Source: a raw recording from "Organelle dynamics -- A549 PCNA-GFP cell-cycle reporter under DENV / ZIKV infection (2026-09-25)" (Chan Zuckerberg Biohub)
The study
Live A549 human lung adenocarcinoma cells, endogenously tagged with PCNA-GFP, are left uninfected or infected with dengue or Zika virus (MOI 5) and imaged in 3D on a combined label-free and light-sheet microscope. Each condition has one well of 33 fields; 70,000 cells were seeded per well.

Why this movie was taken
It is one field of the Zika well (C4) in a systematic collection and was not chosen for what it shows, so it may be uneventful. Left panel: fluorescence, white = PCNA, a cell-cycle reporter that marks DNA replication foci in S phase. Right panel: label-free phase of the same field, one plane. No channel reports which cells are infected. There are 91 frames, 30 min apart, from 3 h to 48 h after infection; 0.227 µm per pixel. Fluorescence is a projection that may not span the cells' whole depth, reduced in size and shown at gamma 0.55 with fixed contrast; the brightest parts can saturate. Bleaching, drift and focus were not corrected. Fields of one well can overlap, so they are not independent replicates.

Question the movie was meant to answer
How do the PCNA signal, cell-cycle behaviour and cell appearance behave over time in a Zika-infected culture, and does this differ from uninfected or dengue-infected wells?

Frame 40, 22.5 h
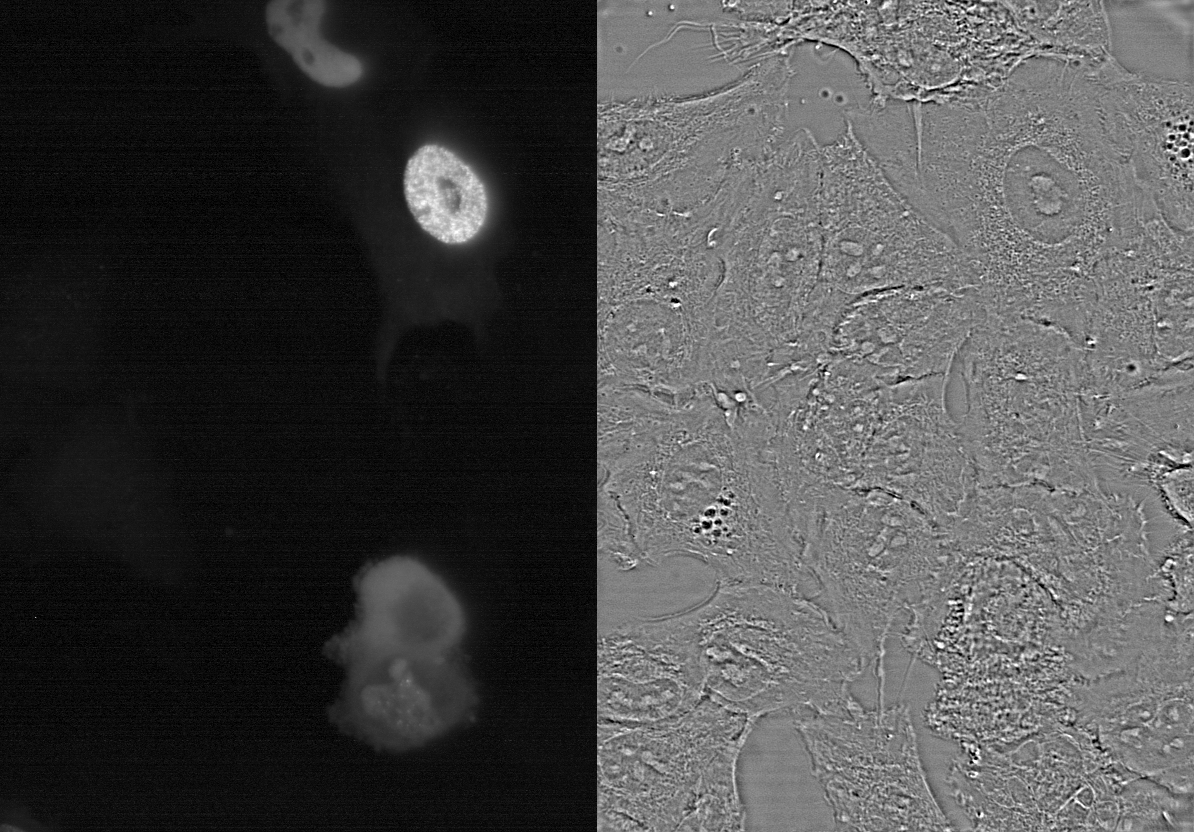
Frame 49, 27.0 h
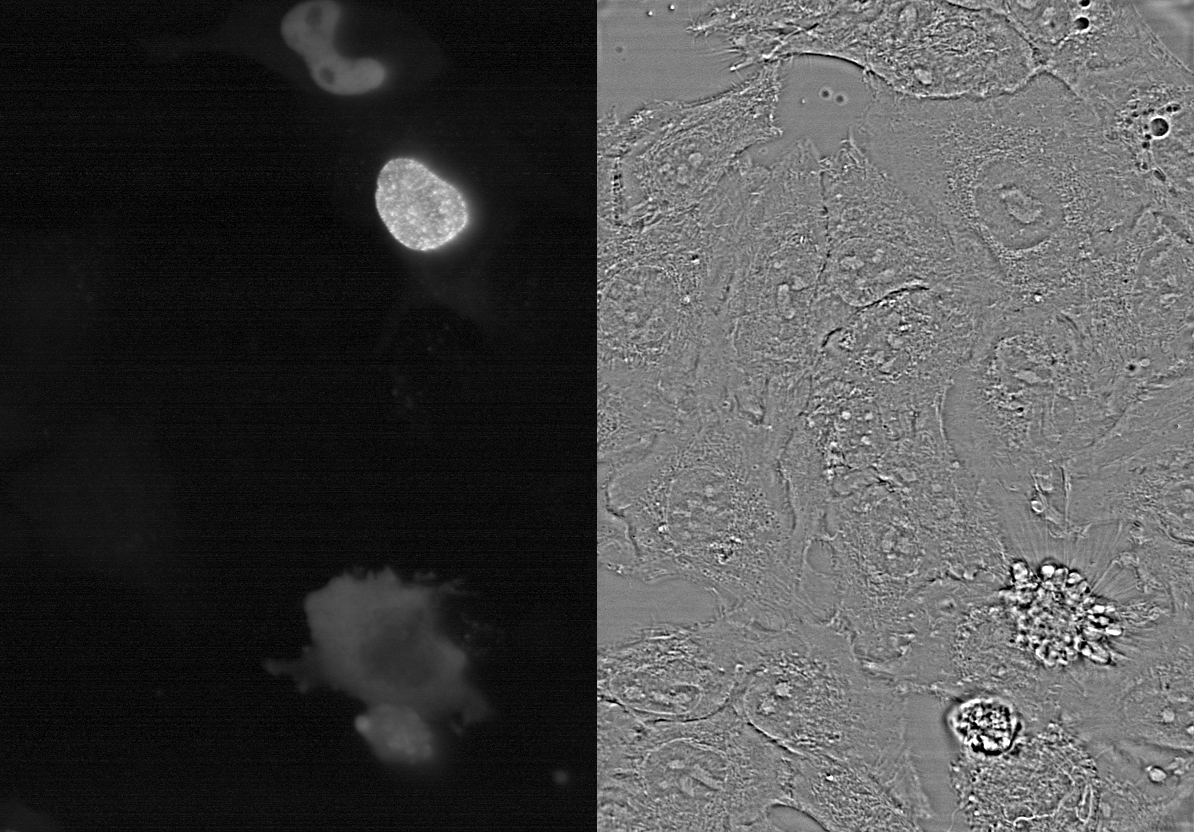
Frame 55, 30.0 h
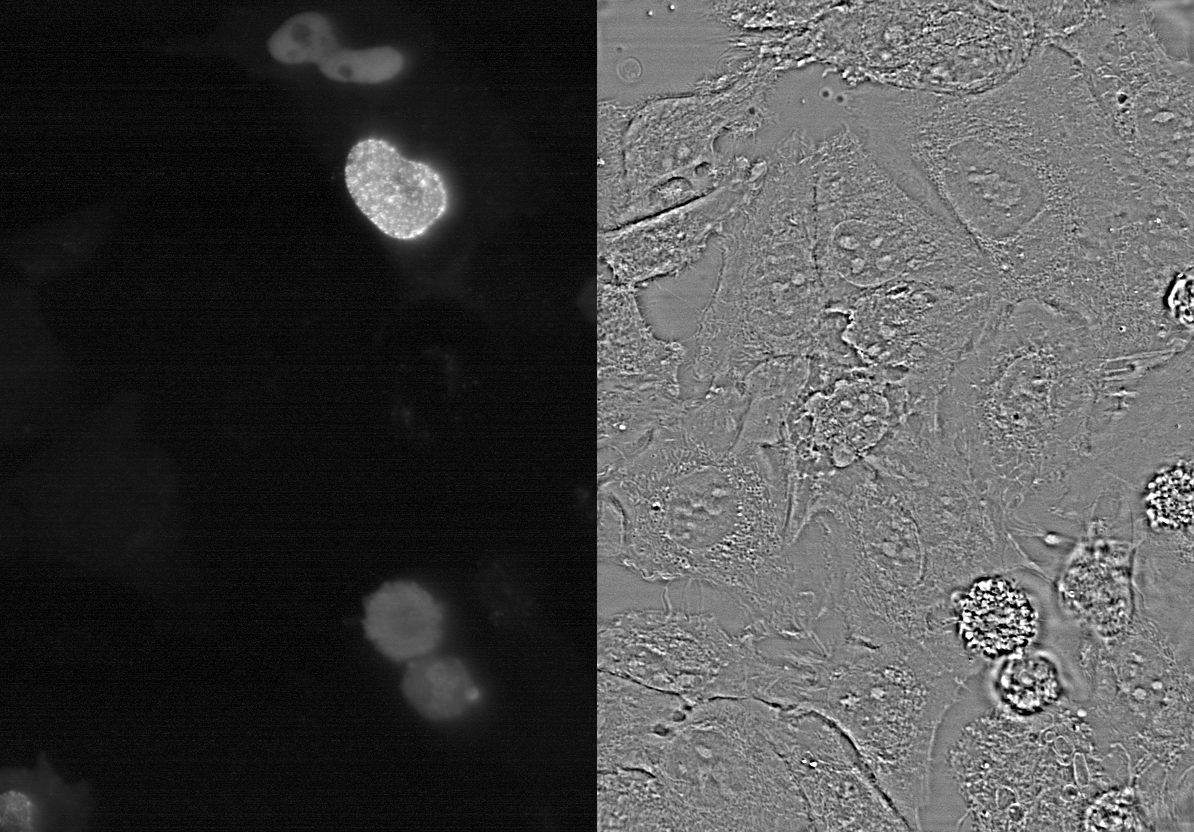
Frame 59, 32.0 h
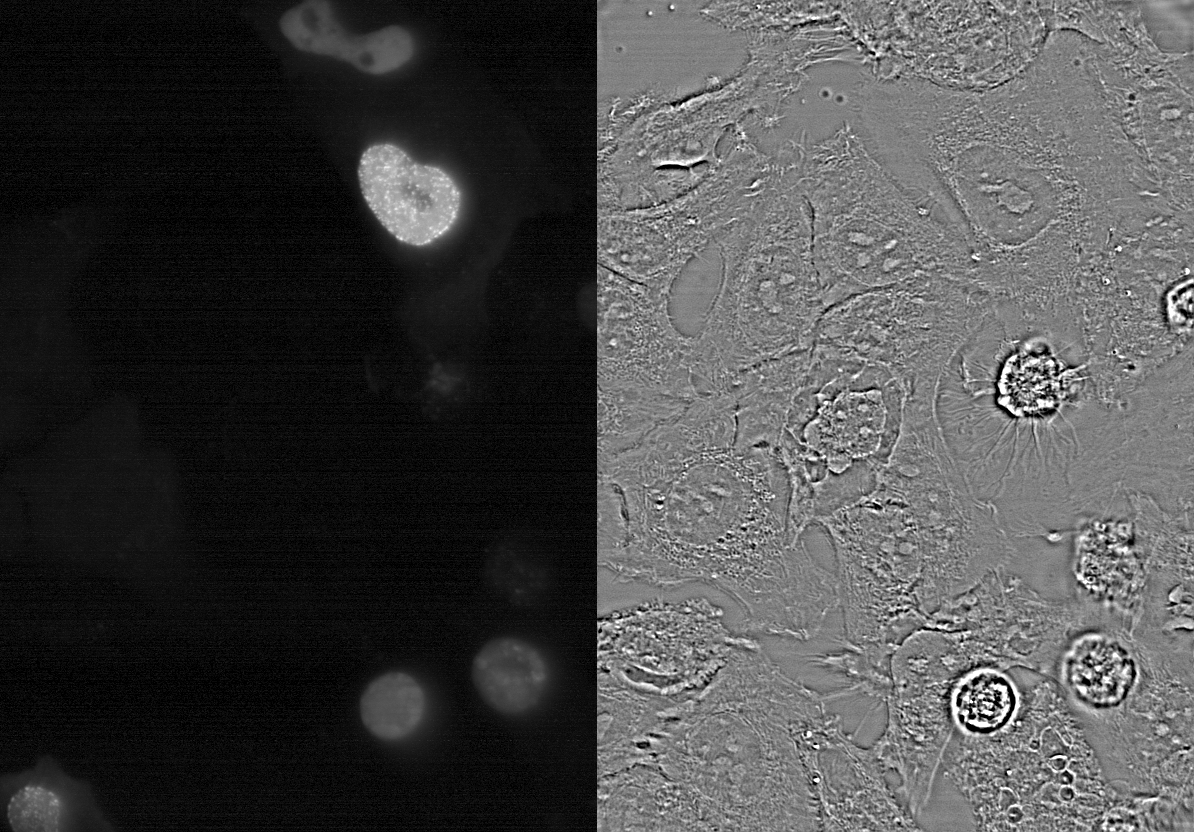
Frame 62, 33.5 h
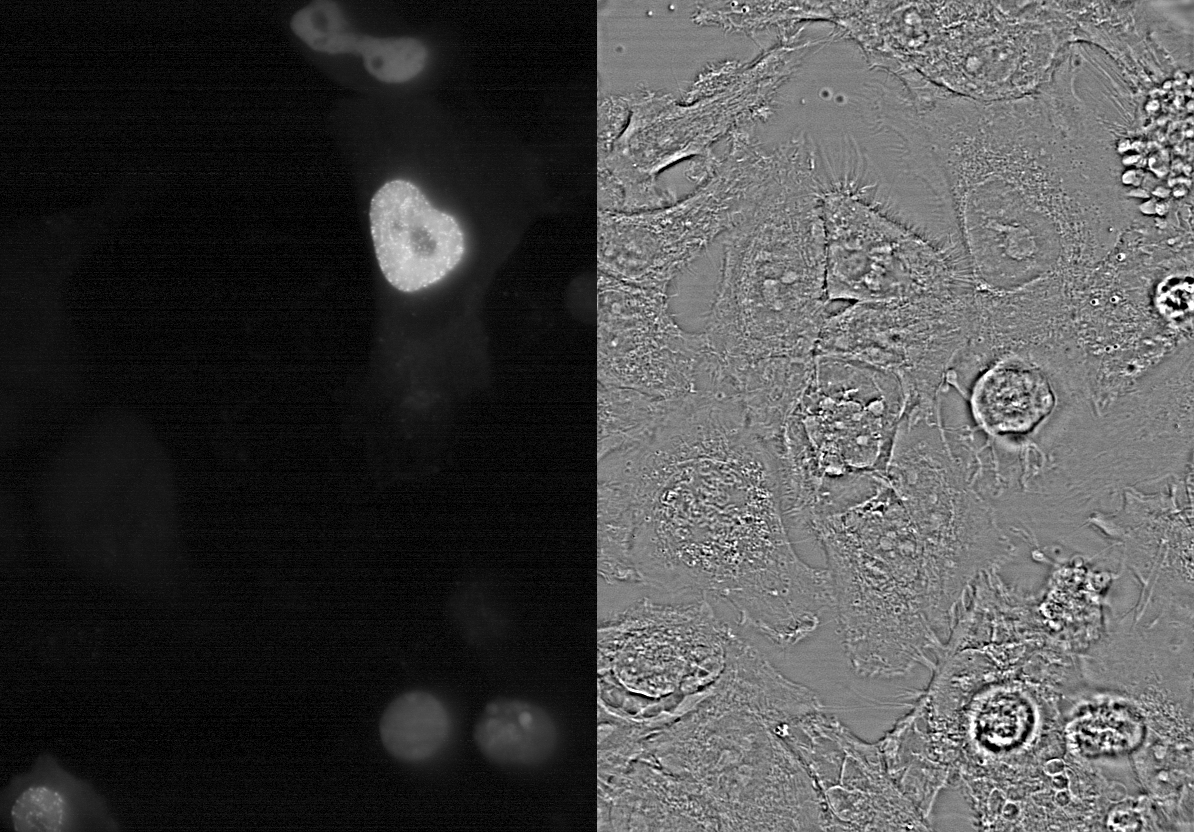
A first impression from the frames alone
Fluorescent puncta gather around the nucleus of an untagged-looking cell hours before it contracts and blebs. Seen: faint puncta in the fluorescence panel lie where this cell is. They are barely visible at 24.5 h, clearer at 26-28.5 h and form broken arcs by 30-31 h. At 31.5-32 h the cell collapses into a blebbed body, and the puncta condense onto that body. The cell shows no clear nuclear PCNA. The earlier notes mention such speckles only on bodies that had already died. Inference: the puncta could be autofluorescent lysosomes or lipofuscin, GFP debris taken up from the neighbour that had trailed across this ground, or stress-related clustering of weakly expressed tag. If the signal regularly precedes contraction, it would be a label-free warning of death in infected cells. Similar faint puncta lay behind the bright cell from about 20 h, so shed fragments are a real alternative.

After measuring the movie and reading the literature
Glowing specks do not reliably forewarn cell death
In a Zika-exposed culture, one apparently unlabelled cell collected faint green specks around its nucleus for about seven hours before it shrank and blebbed, but this clear build-up was seen in only 1 of 8 dying cells examined, so the specks are not a general warning of death and what they are remains untested.

Three tests the biology needs are missing or adverse. There is no untagged parent, second colour or infection marker. A search of both uninfected fields at 24-40 h found no clear living cell with matching puncta. And the death link was counted in only eight cells of one well.

What is seen is solid for one cell. Behind the PCNA-bright cell, a spread cell with a dark nucleus carries faint spots over its granular perinuclear cytoplasm. They travel with it when it collapses into a blebbing ball at 31.5 h. Spots rise from 1-3 at 8-12 h before collapse to 19 half an hour before, against about one expected; displaced control regions stay essentially empty. A spot lies over the cell from the start of filming.

The claim that such spots warn of death fails as a rule. A clear build-up occurs in 1 of 8 dying dim cells. Five show counts around background until contraction, and two are ambiguous because bright neighbours lie against them. The strongest negative is a cell in the same field that had 0-2 spots for 12 h and 11 in the frame when it contracted. The other four negatives are weaker, since the detector finds few spots in those cells even after contraction. A living cell in an uninfected field had similar puncta at 3-7 h, which then faded, and living dim cells in this Zika field carried some later.

The simplest cause, not shown, is ordinary fluorescent vesicles. The projection may not span the cell's depth, so a cell that thickens can bring more granules into view, and the sudden appearance in the second cell fits this. Rising phase texture in the target also fits. But its puncta spread out rather than gathering before collapse, and the rise lasts hours, so real accumulation or uptake of GFP from the neighbour stays open. Spot clusters per frame at 24-32 h were also higher in three Zika fields (2.6-4.0) than in two uninfected fields (1.6, 0.75) or dengue (0.4); dead bodies and cell edges contribute, so this neither proves nor removes an infection effect. Display scaling or noise could not make spots that move with one cell.

The record reports none of this. The nearest opened paper shows stress-raised green autofluorescence in HeLa cells; another shows Zika structures beside the nucleus in A549. What is left as new is one timed cell of unknown mechanism: a confirmed observation, with an unsupported interpretation.

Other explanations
1. GFP material taken up from the bright neighbour (about 25%). For: contact and retraction across this ground. Against: a spot is present from the start; cell B beside the same bright cell had none until contraction. 2. Death- or infection-linked accumulation in some cells (about 12%). For: steady 7 h rise in the target; 7-8 spots near cell C in its last 2 h; clusters per frame at 24-32 h were 2.6-4.0 in three Zika fields against 1.6 and 0.75 in two uninfected fields and 0.4 in dengue, though this count includes dead bodies and bright-cell edges. Against: 5 of 8 dying cells showed none; C touches a ragged bright cell. As a regular warning it is rejected on these cells. 3. Substrate debris (about 3%): contradicted by collapse onto the body. 4. Clustered weak tagged PCNA or tag trapped in a viral or aggresome structure (about 10%): cannot be tested; no nuclear signal seen.

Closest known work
Nearest opened: PMC6092379 (passages opened): green autofluorescence by flow cytometry rises in stressed bacteria, yeast and HeLa cells. Same: green endogenous signal with stress. Differs: whole-cell, chemical stress, no virus, puncta or timing before death. Left as new: one cell's timed perinuclear puncta, of unproven identity. PMC13288479 (passages opened): Zika and West Nile replication vesicles cluster beside the nucleus in A549, aggresome-like, delaying death. Differs: stained viral material, not shown in a GFP channel. Not opened (search openings only): PMC10740933 (lipofuscin granules), PMC6345847 (timed lysosomal permeabilisation in A549 with nanoparticles), PMC4931842 (blue autofluorescence and recent or incipient death in C. elegans).

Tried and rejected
A 70 px region with threshold 2.0 gave the same trend but included the neighbour's edge. Automatic contraction detection mixed deaths with divisions and ruffling, so the 8 cells were picked by eye and are not exhaustive. In C4_0289, of the first nine automatic candidates two were clear blebbing deaths: 403,69 (0-2 spots in the 6 h before) and 363,168 (1-4, beside a bright edge and a row artefact, unclear); the later candidates in that movie were not reviewed. The detector finds only 0-4 spots after contraction in D, E, F and 0-1 at 403,69, so those four negatives are weaker; B is the strongest because the same cell gives 10-15 after contraction. Comparison regions were fixed or simply interpolated. Field-level cluster counts were not used as evidence of living-cell puncta because edges and bodies dominate; a folder that I had not opened (other8) appeared in that call and is not counted.

